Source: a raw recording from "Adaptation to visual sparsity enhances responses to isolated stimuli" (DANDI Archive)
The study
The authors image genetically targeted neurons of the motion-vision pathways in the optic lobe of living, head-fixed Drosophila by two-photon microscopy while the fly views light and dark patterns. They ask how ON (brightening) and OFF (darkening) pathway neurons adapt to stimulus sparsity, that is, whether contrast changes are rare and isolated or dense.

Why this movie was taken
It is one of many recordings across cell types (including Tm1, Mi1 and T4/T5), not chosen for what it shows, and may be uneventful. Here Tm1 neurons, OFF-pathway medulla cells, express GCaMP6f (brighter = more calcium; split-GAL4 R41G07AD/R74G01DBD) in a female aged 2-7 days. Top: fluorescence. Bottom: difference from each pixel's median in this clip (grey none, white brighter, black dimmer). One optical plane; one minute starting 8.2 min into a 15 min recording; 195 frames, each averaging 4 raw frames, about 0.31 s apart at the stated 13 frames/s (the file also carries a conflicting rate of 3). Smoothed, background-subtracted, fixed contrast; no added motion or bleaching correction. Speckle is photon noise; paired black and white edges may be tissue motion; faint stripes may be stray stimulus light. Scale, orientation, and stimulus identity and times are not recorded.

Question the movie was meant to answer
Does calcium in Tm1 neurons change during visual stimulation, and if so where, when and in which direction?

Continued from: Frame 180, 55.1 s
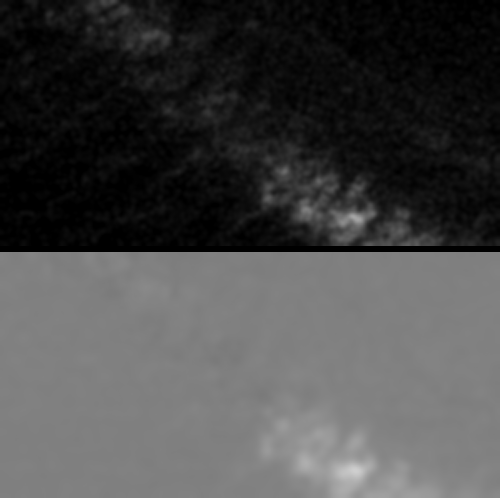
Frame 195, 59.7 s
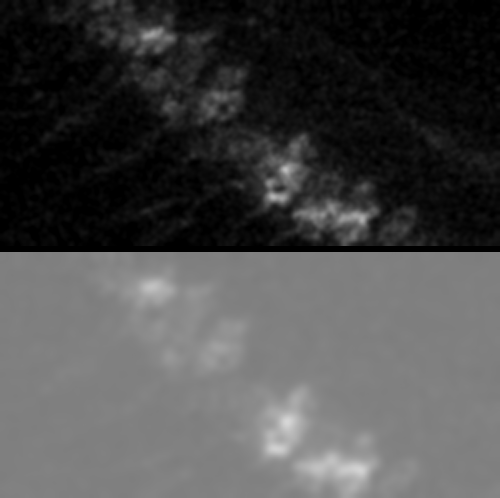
Tm1 columns are driven in several further rounds, each with a different spatial pattern, so local dark contrast is probably still changing across their part of the visual field. At 55.4 s the ring-like arbor and the opposite end rebound briefly before fading by about 56.3 s. The column at the edge of the imaged field then takes the lead. Its calcium reaches the display ceiling at 56.6 s, while the arbors beside it rise moderately, and all are nearly at rest by 57.5 s. After a small ring-like response at 57.8 s, the edge column fires again from 58.2 s and peaks at 58.5 s almost as strongly as before. Activity spreads inward by 58.8 s, when the ring and the compact arbor peak while the edge is already falling.

After near-rest at 59.4 s, the lead has moved inward at 59.7 s. A ring-like arbor and its neighbours are strongly raised, the opposite end and the middle's compact arbor join, and the edge column is only weakly active. The edge column's two nearly equal peaks, about 1.8 s apart, give no sign of strong adaptation there.

Sharper knobs and neurites at 59.7 s suggest that better focus adds to the rise, but the near-median gap between active arbors and the weak edge column still point to selective drive.

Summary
Tm1 neurons relay local darkening through the medulla to T5. OFF input, chiefly from L2, depolarizes them, calcium enters and GCaMP6f brightens. Neighbouring columns view neighbouring parts of the scene, so the changing patchwork here probably reports local dark contrast. The activity has a busy start, a sparse middle and a busy end. The ring-like arbor and the cluster peaked at 0.3 s, and the band was quiet at 5.2 s. Different columns then led in turn: the cluster's end at 7.4 and 8.3 s, the ring's end at 9.2 s, both ends at 11.4 s and the outer pair at 18.8 s. One of that pair stayed above rest to 26.5 s, but with large repeated swings. The middle peaked at 27.7 s. From about 30 s most columns rested, broken by brief local responses: the cluster's end at 33.8, 45.8 and 49.5 s, and the inner cluster with the compact arbor at 37.5 s. Activity became frequent again from 50.5 s. Strong bursts followed at 51.7, 52.9 and 54.8 s, then the edge column at 56.6 and 58.5 s and a mixed pattern at 59.7 s. Most bursts fell steeply within one or two 0.31 s frames. Strong responses after rest argue against lasting rundown.

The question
The movie answers this partly. It clearly shows that Tm1 calcium changes, where and when. Increases above rest occur in arbors along one band, in shifting subsets: the ring-like arbor at 0.3 s, outer arbors at 18.8 s, the middle at 27.7 s, the cluster's end alone at 33.8 and 45.8 s, the knobbly group at 51.7 s and several arbors at 59.7 s. Opposite changes in neighbours argue against movement or focus as the main cause. Convincing drops below rest are absent: the slight sub-median patches could be resting level, and Tm1 terminals in other work gave no calcium response to bright bars (PMC8371135). The movie cannot show that visual stimulation caused these changes, that darkening drove them, or that sparsity changed them, because stimulus identity and times are missing.

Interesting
Columns that rose at different times sometimes fell together (53.2, 55.1 s). This could reflect a shared stimulus end, brightening or wide-field inhibition. I am moderately sure of the timing but unsure of the cause, since hazier knobs suggest small focus shifts. Align faster imaging to the stimulus, add a calcium-insensitive marker, and reduce GABA or glutamate-gated inhibition in Tm1.

The knobbly group's inner arbors, after some 20 s of rest, peaked highest at 51.7 s and reached only about two thirds to four fifths of that at 52.9 and 54.8 s. The edge column, in contrast, peaked almost equally at 56.6 and 58.5 s. This could be adaptation to denser drive or simply different contrast. I am fairly sure of the sizes, but not the cause. Map each column's receptive field, then repeat identical dark flashes at sparse and dense intervals.

Thin neurites sometimes brightened with arbors (8.3, 52.6 s), but at 49.5 s they also brightened near resting arbors, and a process beside the long-active arbor brightened at 9.2 s when a neighbouring group led. Calcium probably enters neurites during depolarization, but which arbor each belongs to, and how much focus adds, is unclear. My confidence is low to moderate. Image sparse single Tm1 cells in volumes, with voltage and calcium indicators.

